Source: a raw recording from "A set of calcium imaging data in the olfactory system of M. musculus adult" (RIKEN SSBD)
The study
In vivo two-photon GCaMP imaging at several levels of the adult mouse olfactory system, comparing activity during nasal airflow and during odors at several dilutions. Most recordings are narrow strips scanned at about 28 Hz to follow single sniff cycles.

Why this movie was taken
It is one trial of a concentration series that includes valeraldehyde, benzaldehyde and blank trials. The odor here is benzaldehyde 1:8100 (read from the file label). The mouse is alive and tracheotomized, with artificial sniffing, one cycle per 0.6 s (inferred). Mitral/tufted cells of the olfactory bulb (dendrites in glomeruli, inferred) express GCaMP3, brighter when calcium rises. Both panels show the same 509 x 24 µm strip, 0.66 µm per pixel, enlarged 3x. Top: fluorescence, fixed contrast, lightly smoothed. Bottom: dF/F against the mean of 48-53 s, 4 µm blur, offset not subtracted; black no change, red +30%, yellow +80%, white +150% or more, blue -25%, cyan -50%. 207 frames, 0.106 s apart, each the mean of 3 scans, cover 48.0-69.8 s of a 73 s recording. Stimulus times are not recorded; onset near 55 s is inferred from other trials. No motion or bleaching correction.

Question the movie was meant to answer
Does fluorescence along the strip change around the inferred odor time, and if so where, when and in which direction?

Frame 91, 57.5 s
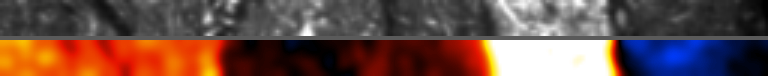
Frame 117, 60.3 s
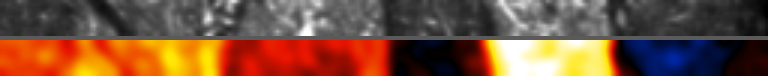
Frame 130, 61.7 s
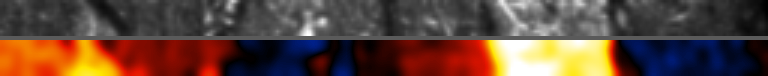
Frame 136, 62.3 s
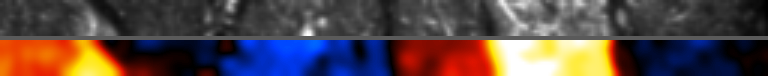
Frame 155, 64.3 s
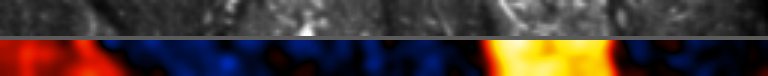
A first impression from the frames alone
A small wedge of tissue ramps slowly through the odor and peaks about 1 s after the second glomerulus beside it collapses. Seen: the band climbs from about 40% to 60% by 60.3 s, 70% by 61.7 s and 80% near 62.4 s, then drops below 30% by 64.3 s. Over the same time the second falls to about zero and the tissue outside stays near 45%. Its oblique edge follows the dark linear structure, and the raw fluorescence of the bright process there also grows. Inference: a juxtaglomerular cell or a separate tuft bundle integrates odor input, or is released from inhibition when the second glomerulus falls silent. If the dark line is a vessel, a perivascular or glial source should also be considered, although expression is inferred to be mitral/tufted. No neighboring tissue shares this time course.

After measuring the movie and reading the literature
A separate patch ramps up during weak odor
In one trial with weak benzaldehyde, a small patch of mouse olfactory bulb wedged between two fast-responding patches brightened slowly for several seconds and peaked about one second after the odor apparently ended, and in all four odor trials its signal could not be explained by its two neighbors.

What is missing comes first: there is no repeat of this odor dilution, no anatomy and no receptor block. The ramp is therefore one event in one trial of five movies, and its cause is untested.

The event itself is there. Left of a dark oblique line, a wedge about 38 um wide jumps at odor onset, sits near +36% until 58 s, climbs to +77% near 62.4 s and is down to +30% by 64.2 s. Meanwhile the second glomerulus drops to zero and the outer one stays near +43-53%. The rise is +0.60 against a baseline null of 0.01-0.09, fills 94% of the wedge's pixels and is matched nowhere else in the strip. Lateral shift, repeated frames and saturation show no sign. Averaging three scans and blurring by 4 um cannot create it, though display scaling alters its size.

The boldest claim kept is that the wedge has its own time course in 4 of 4 odor movies. Its two neighbors explain it with R2 of 0.55-0.85, while control regions reach 0.98-1.00; the blank cannot tell. With valeraldehyde 1:8100 the wedge falls first, and with 1:100 it outlives the outer glomerulus. The inference, about 60%, is a corner of a separate glomerulus. Against it, this trial shows no sharp border with the outer tissue, and late in benzaldehyde 1:900 the two are alike. A sub-region of the outer glomerulus remains possible.

Release from inhibition by the second glomerulus is poorly supported. About two thirds of the rise (64 of 95 units) is over by 60.9 s, while that glomerulus is still active, and the rise does not speed up when it collapses. One wedge half did show a steep late slope and the other did not, over a window too short to trust. The collapse is probably just the end of the odor, since the blank switches then too. The blank wedge also brightens slightly, and subtracting it removes about two thirds of the late gain (0.031 to 0.011), so the late peak may be partly an airflow effect.

Sniff modulation in the wedge falls threefold during the ramp, but assuming 20% bleed from the opposite-phase neighbor the fall is only about twofold. The ramp survives all seven bleed settings.

Slow facilitating and outlasting glomerular responses that depend on odor and concentration are reported in PMC8059884. The probable source paper could not be read. This is a real observation and a new instance of a known kind. Repeats at this dilution with the whole glomerulus in view would settle it.

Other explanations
One juxtaglomerular cell, tuft or sub-region inside the outer glomerulus: about 15%. For: no sharp border, and similar late behavior with benzaldehyde 1:900. Against: about 38 um wide, uniform, separates from the outer tissue with both valeraldehyde dilutions.
Release from inhibition by G2: about 10%. For: G2 declines slowly while the wedge climbs, and the right wedge has a steep slope of 0.46/s at 61.3-62.4 s (left half only 0.05/s, and the window is under two sniffs). Against: 64 of the 95-unit one-sniff-averaged rise from 57.9 to 62.1 s is over by 60.9 s, with G2 at 100 of 134 units; the wedge gains 34 units in 60.0-61.2 s and 20 in 61.2-62.1 s, and is nearly flat after blank subtraction. At 1:900 it falls when G2 falls. Inhibition from outside the strip and receptor block are untested.
Mixture or bleed of the neighbors: about 3%. Removing up to 40% of G2 or 60% of the outer signal leaves the ramp in 7 of 7 settings.
Focus drift or motion: about 3%. Lateral shift 0 px and no comparable brightening elsewhere; small axial shifts are not excluded.
Perivascular or glial signal: about 2%. The wedge follows sniffs and steps quickly at odor onset; expression type is only inferred.
Carry-over or single-trial variation: about 7%, not testable. The 1:900 trial still had the wedge near +0.8 at 70 s; baseline here is flat apart from about +0.12 (gray scale) at 54 s.

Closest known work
PMC8059884 (opened at passages): nearest. Glutamate and calcium imaging of mitral/tufted dendrites in mouse glomeruli. Reports slow 'facilitating' rises, prolonged increases that return slowly after odor offset, differences between glomeruli for one odor and between odors in one glomerulus, more adaptation at higher concentration and slow rises in weakly responsive glomeruli; glutamate and calcium patterns correlate. Same: slow rise, long tail, odor and concentration dependence. Left as new: only this instance, with a roughly 6 s odor and a peak after apparent offset.
PMC3578271 (opened at passages): juxtaglomerular OFF cells, clustered within 20 um of the parent glomerulus. Same: rise near offset. Different: single cells; the wedge rises during the odor.
PMC11908152 (opened at passages): mitral/tufted glomeruli, including benzaldehyde, with varied concentration curves; about amplitude, not ramps.
PMC3610170 (opened at passages): responses depend on sniffing and offset can give apparent responses; no ramping glomerulus in the passages read.
PMC6597857, PMC6397951, PMC5890244 (abstracts or openings only): glomerulus- or cell-specific timing.

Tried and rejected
Weighted sum of the flanks: rejected in 4 of 4 odor movies against controls; in the blank the wedge R2 is 0.49 but residual 0.053 is at noise level, so that movie decides nothing. Bleed: ramp survives, loss of sniff modulation only partly. Sharp wedge/outer border: looked for, not found in this trial (bands near the dark line change shape with row, so they are hard to read). Lateral drift, repeated frames, saturation: no sign. Whole-strip phase correlation gave shifts up to 223 px, an estimator failure, replaced by a bounded landmark search. Short slope windows gave conflicting halves, replaced by one-sniff averaging. ROIs in other movies were off by up to 12 px in a check and re-aligned for; a check values for those movies are not used for the wedge. Valeraldehyde 1:100 moved by 1 px in late epochs.
Processing: each frame averages 3 scans (0.106 s against a 0.6 s sniff), with 4 um blur and light smoothing. These cannot make a seconds-long local rise and apply equally to the neighbors. Display scaling changes its size (0.77 against 1.46) but not its shape. The excerpt ends before 73 s.

